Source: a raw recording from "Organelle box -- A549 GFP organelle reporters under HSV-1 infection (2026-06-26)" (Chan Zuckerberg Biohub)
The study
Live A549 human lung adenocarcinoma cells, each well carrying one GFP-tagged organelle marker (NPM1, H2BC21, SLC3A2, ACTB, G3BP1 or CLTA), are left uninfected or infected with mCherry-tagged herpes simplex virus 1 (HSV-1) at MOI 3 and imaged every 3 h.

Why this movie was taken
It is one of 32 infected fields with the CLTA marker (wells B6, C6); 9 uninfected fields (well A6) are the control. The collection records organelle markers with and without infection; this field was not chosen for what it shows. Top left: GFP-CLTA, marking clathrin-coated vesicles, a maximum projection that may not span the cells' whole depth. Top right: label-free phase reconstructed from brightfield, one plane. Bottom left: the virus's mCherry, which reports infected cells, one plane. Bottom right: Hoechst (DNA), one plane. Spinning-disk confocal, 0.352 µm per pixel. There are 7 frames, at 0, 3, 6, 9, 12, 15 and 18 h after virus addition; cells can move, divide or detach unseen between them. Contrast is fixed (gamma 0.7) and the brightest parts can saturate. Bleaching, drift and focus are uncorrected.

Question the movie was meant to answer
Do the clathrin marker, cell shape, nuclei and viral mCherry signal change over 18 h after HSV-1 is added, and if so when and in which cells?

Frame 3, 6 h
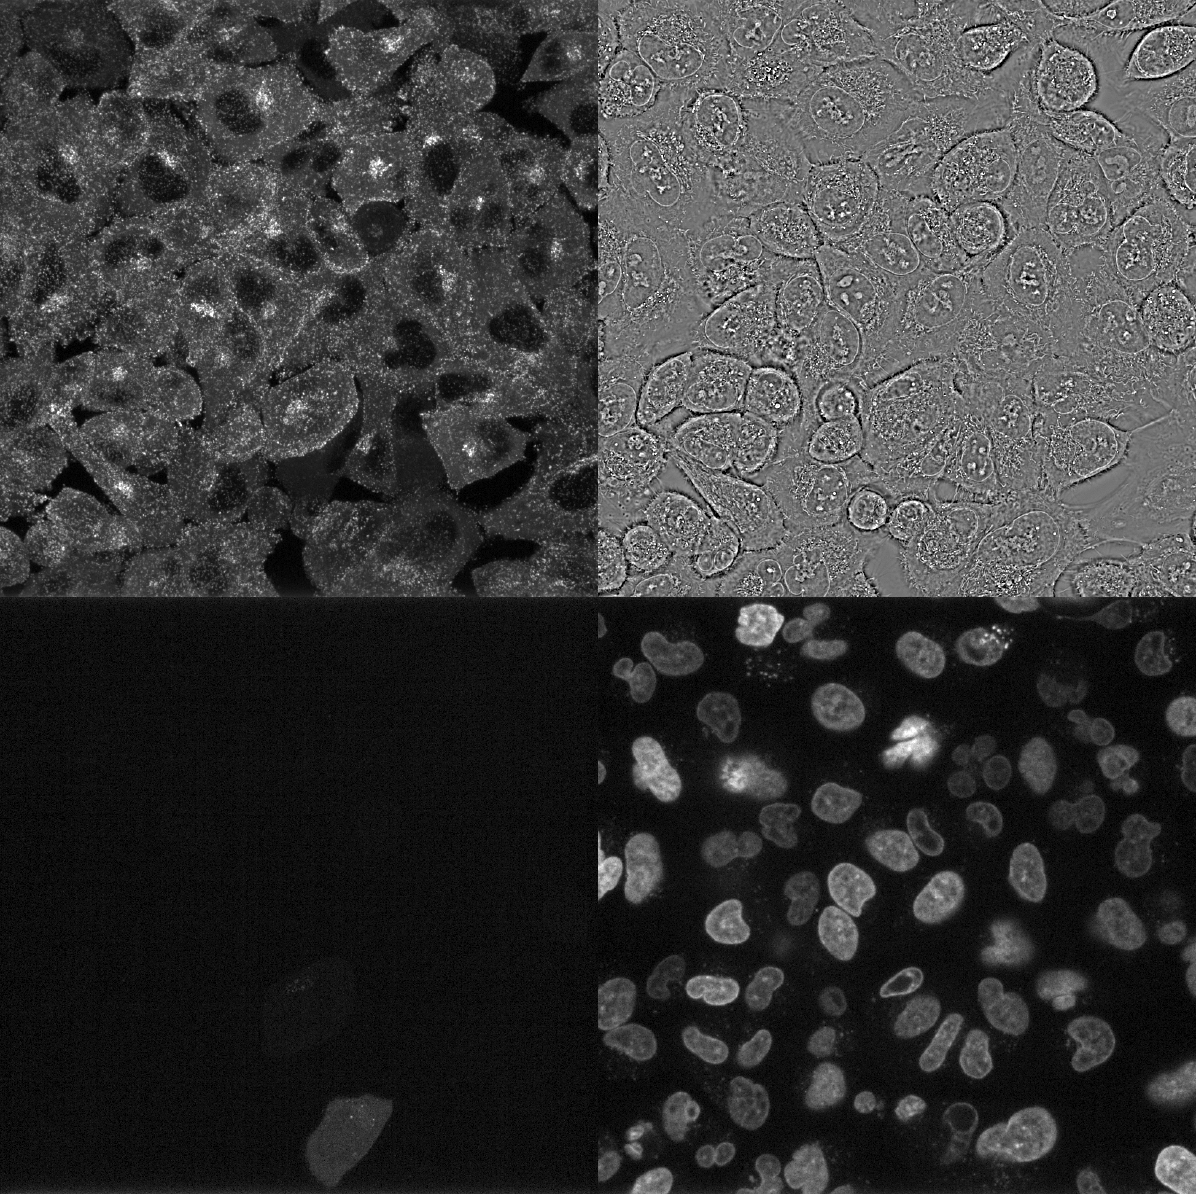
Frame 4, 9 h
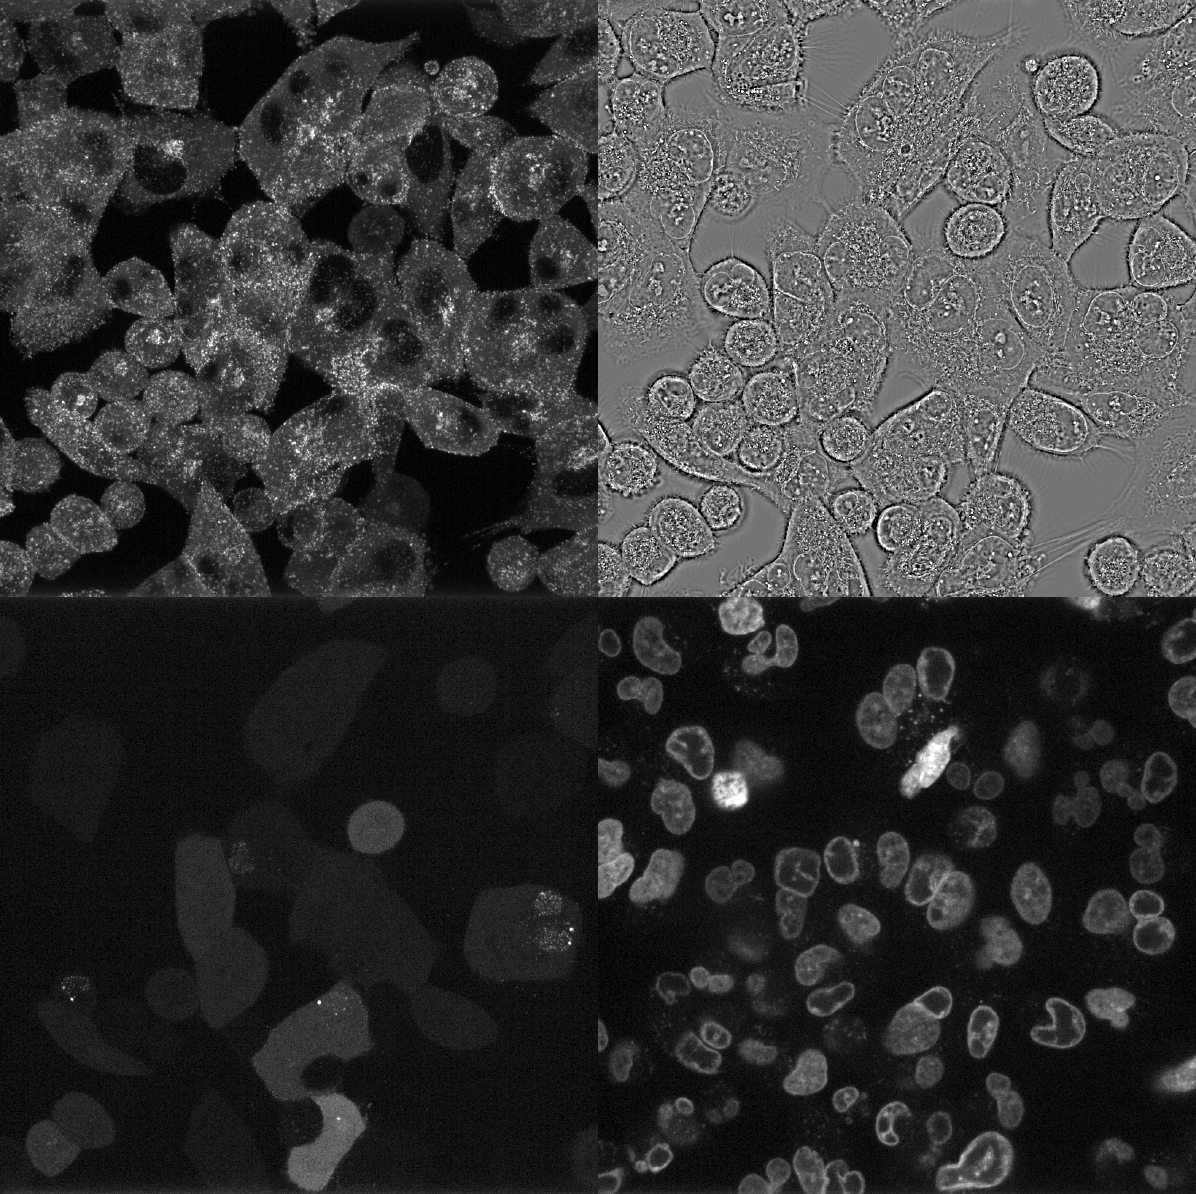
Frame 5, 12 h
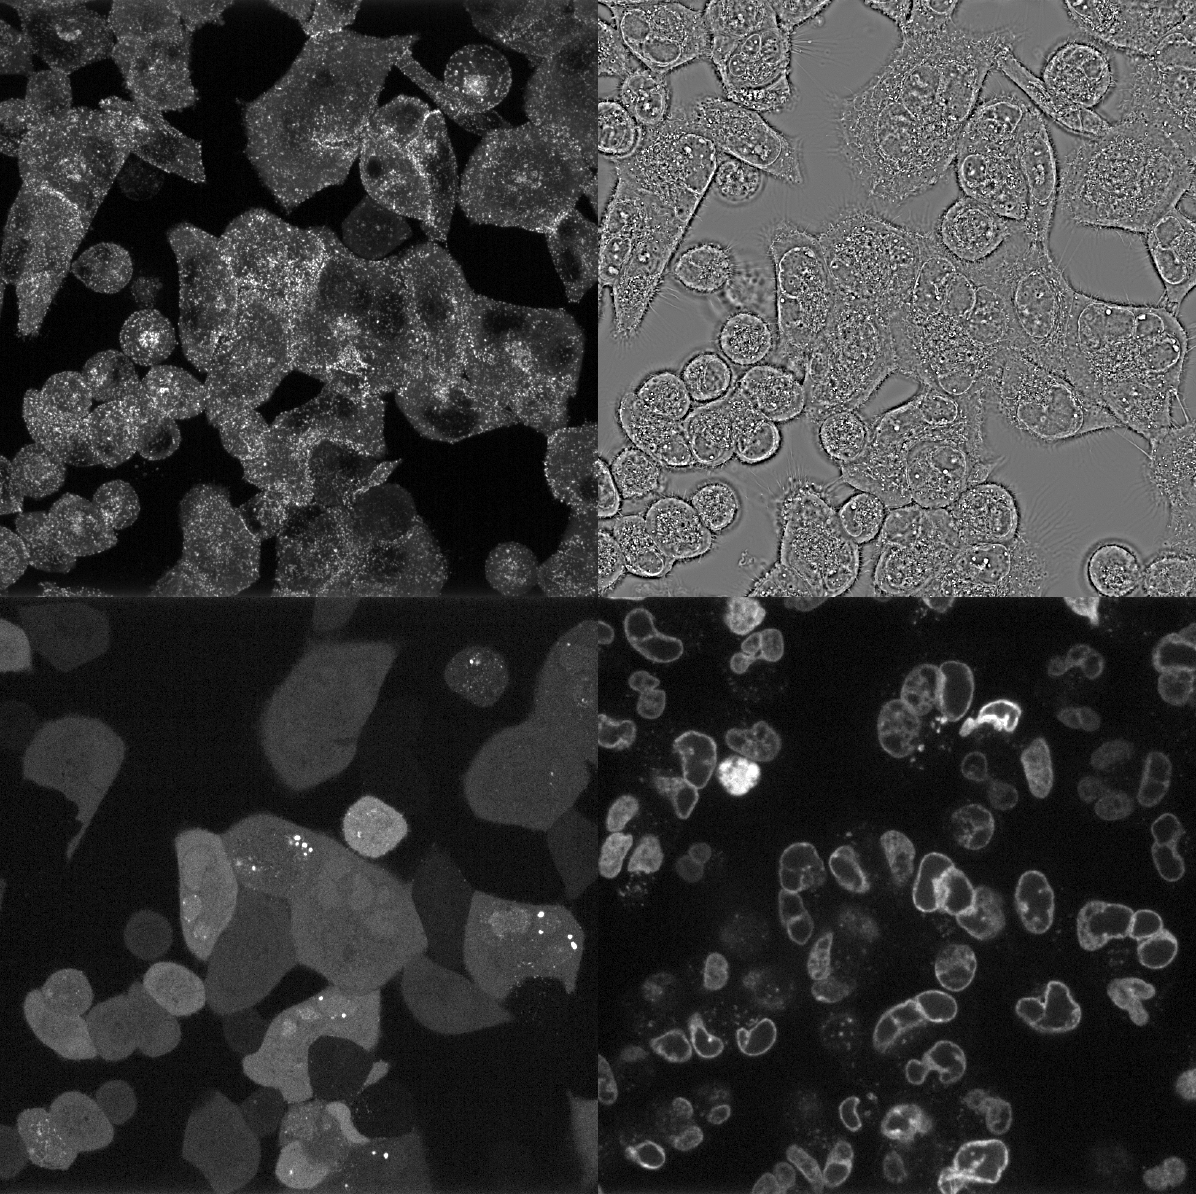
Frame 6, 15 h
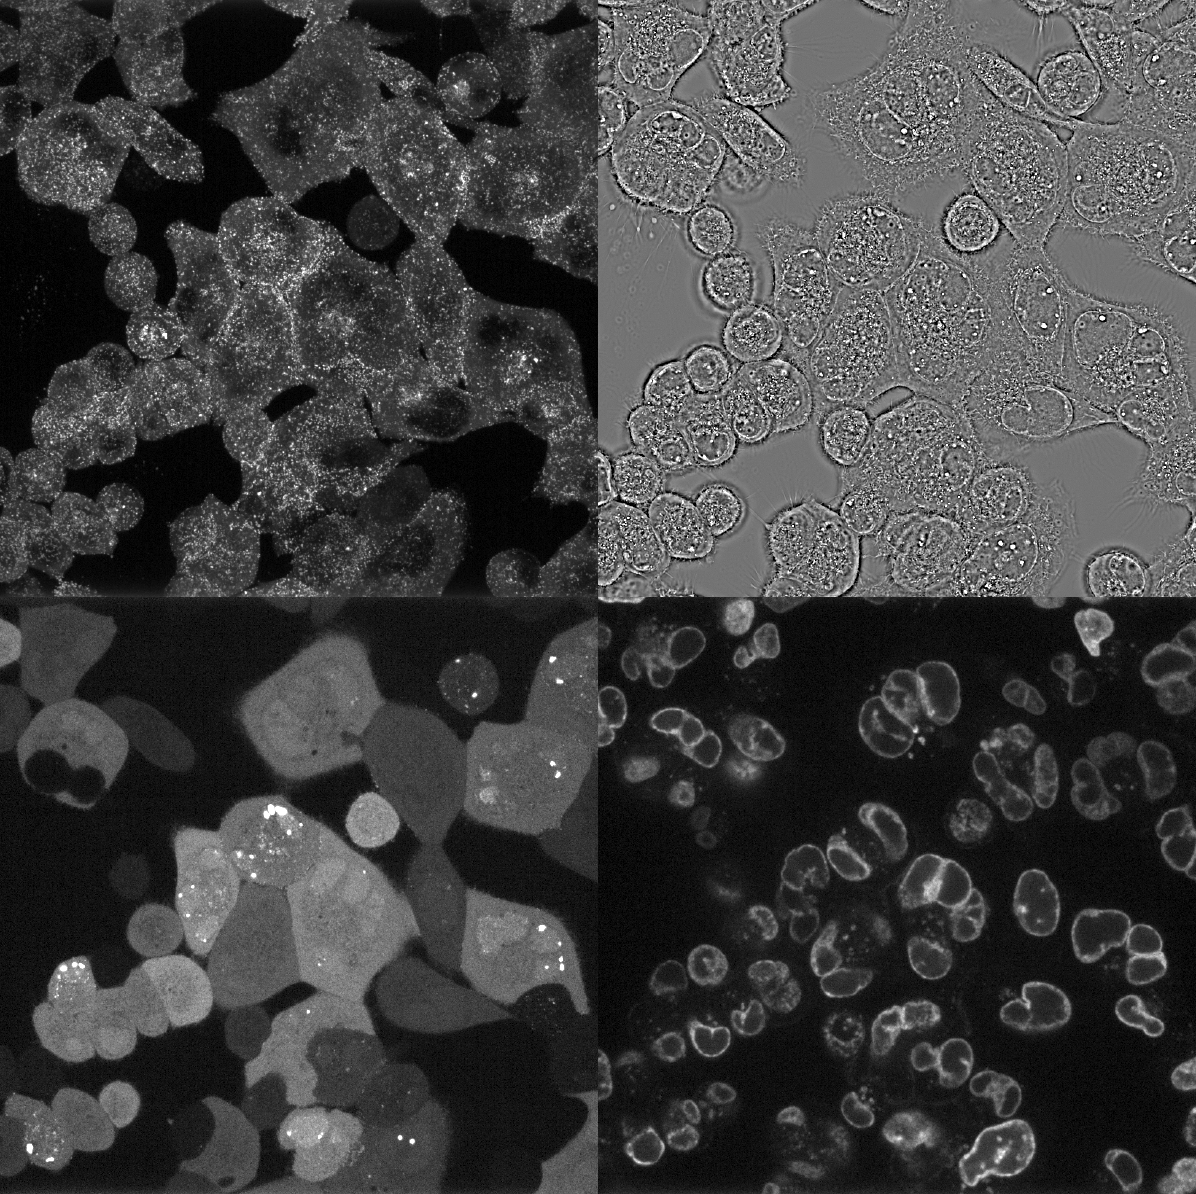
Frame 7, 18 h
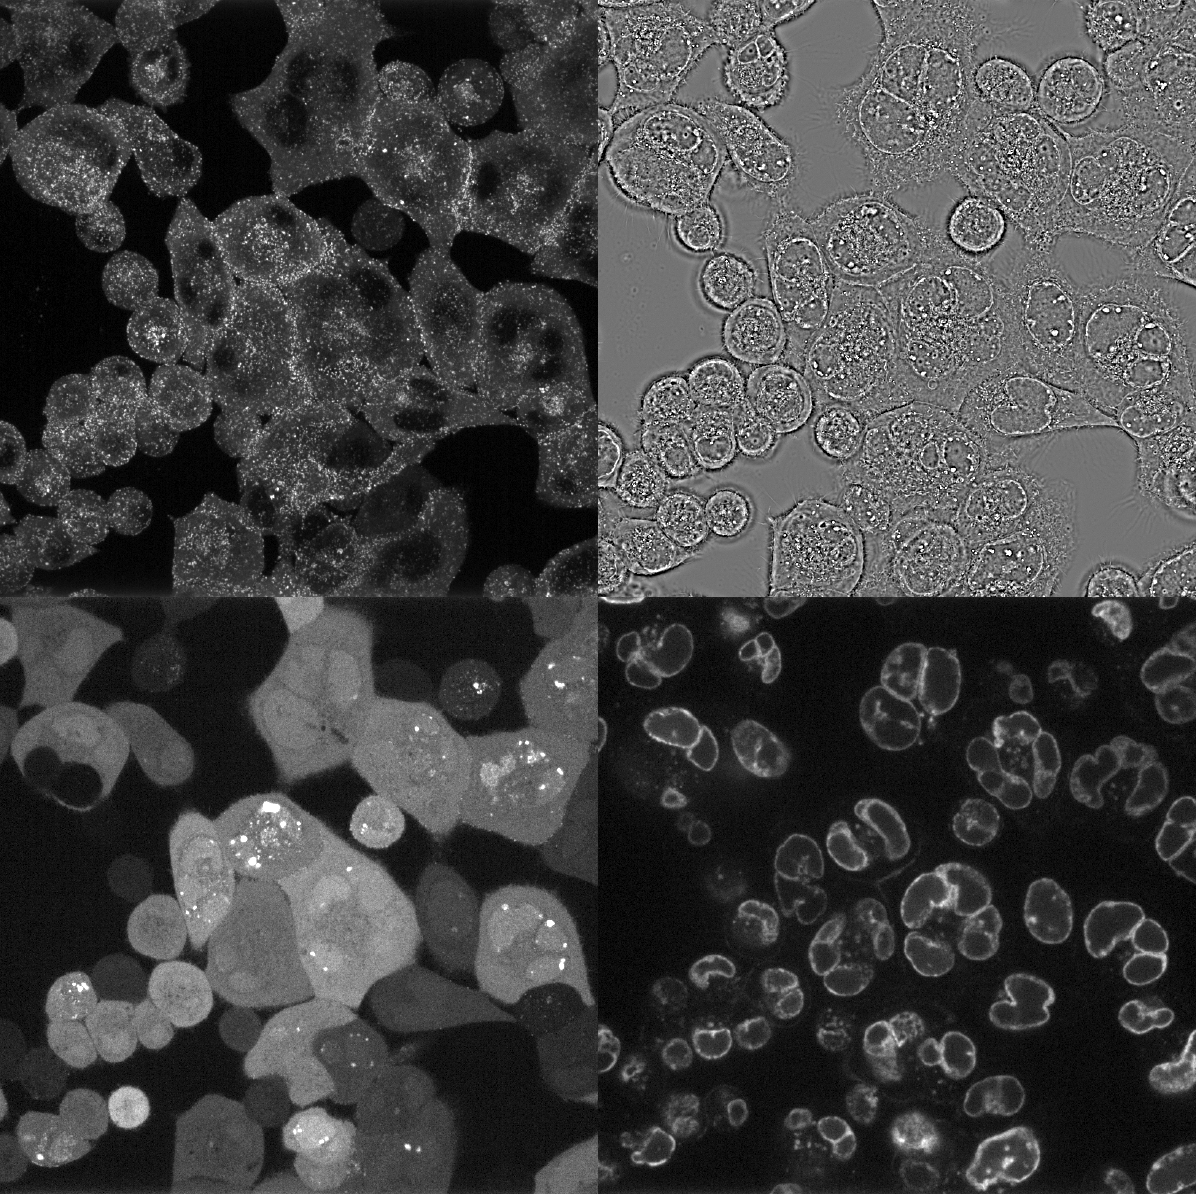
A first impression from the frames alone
Two infected neighbours apparently fuse, and the merged cell then rapidly raises viral expression. At 12 h a clathrin-rich border separates two cells with almost no mCherry. At 15 h one outline with even mCherry surrounds about four nuclei, and by 18 h its mCherry has more than doubled and puncta have appeared. Fusion by viral glycoproteins is the simplest reading, and fusing HSV-1 variants are known to arise in culture. It is notable that the merger seems to precede strong expression, so glycoproteins on a brighter neighbour or at low level may suffice. Most other contacts keep sharp mCherry steps, so fusion would be selective. Overlap in one plane is not excluded.

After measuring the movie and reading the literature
Two HSV-1-exposed lung cells appear to fuse
Between 12 and 15 hours after herpes virus was added, a human lung cell just starting to show the viral reporter appears to have merged with a neighbour that showed none, and a similar merger was seen in a second well.

Tests that would prove fusion, a membrane dye, z-stack or mixing of two colours, are not available here, and uninfected mergers were not counted. What follows is one event in this movie and one similar event in another well: 2 likely events in 4 infected fields opened.

HSV-1 carries fusion proteins, but published work says ordinary infection rarely fuses cells, while certain variants do so readily. At 12 h a clathrin-rich ridge separates a multinucleate cell just above background from a spindle-shaped cell at background. At 15 h the ridge is gone, there is one outline, and mCherry crosses the old border without a step. Large boxes differ by under 2%, small discs by 5.5%, and rims are brighter by up to about 11%. Both sides still agree within 4% at 18 h.

Matching brightness alone is weak. Among 12 control contacts at 15 h, 11 differ by at least 10.5%, but a thread to cell K matches at 5.0%. It diverges by 18 h, and none of 8 control contacts matches at both times. The pair was picked for looking merged, so this flatters the case. Two engulfed cells in the frame appear as dark holes, unlike the spindle nucleus. I put joined cytoplasms at about 85% and a viral cause at 75%.

In C_6_8 a reporter-negative cell lies in one outline with a positive neighbour three hours later, though about a 10% difference and a local clathrin peak remain.

The merged cell's rise from 15 to 18 h, 2.96-fold, is the fastest of 6 cells at similar level in that interval, and exceeds 7 rough tracks in other fields. Cells at similar levels earlier reached 2.7-2.8 here and 3.5 in C_6_8. So the first reader's rapid rise is real for its hour, but its cause is untested. That merger preceded strong expression is not shown, because the donor could have brightened for most of the unseen three hours. The promoter is not stated.

The spindle nucleus hollowed mostly before the merger (core/rim 1.70 at 9 h, 1.05 at 12 h), so the negative cell may already have been infected. Four nuclei prove little, since the donor was multilobed early.

Could the imaging produce this? The clathrin panel is a maximum projection, so a border could be blurred by signal from another height, and the mCherry and Hoechst panels are single planes, which cannot exclude overlap. Three-hour sampling hides the merger itself. Gamma was inverted and the cell body is unsaturated. Nearest opened work is PMC5962101; only a live A549 example remains new.

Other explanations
1) Overlap in one plane: about 9%. Two engulfed cells here appear as dark holes (24-26 in a host at 247); the spindle nucleus does not. Not excluded without z-stacks.

2) Two separate cells with similar mCherry: about 4%. Matches do occur: 1 of 12 control contacts at 15 h, 1 of 7 at 18 h, 0 of 8 at both. Clathrin ridges may fade without fusion.

3) Spindle cell left and another nucleus replaced it: about 2%; an elongated nucleus of similar area stays (1415, 1475 px).

4) Pre-existing multinucleation or failed cytokinesis: explains the donor's lobes, not the separate spindle cell at 12 h.

5) Real fusion unrelated to virus: about 10%; not testable, since no uninfected merger count was made.

6) Drift or focus: shifts at most 3.5 px between 12 and 15 h; neighbouring borders remain sharp.

7) Fusion driven by a brighter neighbour: left and right neighbours remain stepped at 15 h (74% and 65%) and 18 h (29% and 21%), so no shared cytoplasm is indicated. Their surface proteins, or fusion from without, are untested.

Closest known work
Nearest opened: PMC5962101, HSV-1 syncytia in Vero cells. Says fusion is rare in HSV-1 infection; syncytial variants map to gB, gK, UL20, UL24; gB syncytial virus prefers uninfected neighbours, with 20% fusion at 12 h; gK mutants prefer infected ones. Same: virus, time scale, fusion with uninfected neighbours. Differs: cell type, fixed or flow endpoints in the passages read. Left as new: only a live example in A549 bracketed to 3 h.

PMC13556964 (opened): review; a caption describes infected cells fusing with adjacent uninfected tumour cells.

PMC2453120 (opened): syncytial gB/gK HSV-1 in Vero and 4T1 cells, 48 h plaques; also says HSV can spread by limited fusion.

PMC7539533 (opened): temporal proteomics; passages read do not give a gB-to-fusion delay.

PMC10892784 and PMC1779275 (abstracts only): hyperfusogenic gB; fusion from without.

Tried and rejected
My first draft called the later rise ordinary; the time-matched comparison contradicts this and the claim is narrowed. It also offered nuclear hollowing as following fusion: core/rim is 1.43 (6 h), 1.70 (9 h), 1.05 (12 h), 0.97 (15 h), 0.65 (18 h), so most of the fall came before the merger. Withdrawn; focus or earlier infection could explain it.

The random-pair test (1 of 91 within 3% at each time, 0 at both) used mostly non-touching cells and is replaced by touching pairs. The 36-point grid strayed outside the cell and is invalid. Integrated Hoechst dye sharing: unusable (focus, saturation). Pixelwise growth: contaminated by movement. A C_6_2 candidate keeps an mCherry step; a right-edge candidate in the main field is unresolved (13.6% and 13.8% apart). A 12 h donor box that caught a bright neighbour (38.5) was replaced by discs. A 12 h control GFP box missed the dim cell; the 18 h value (38 against 158) shows only one persistent contrast.

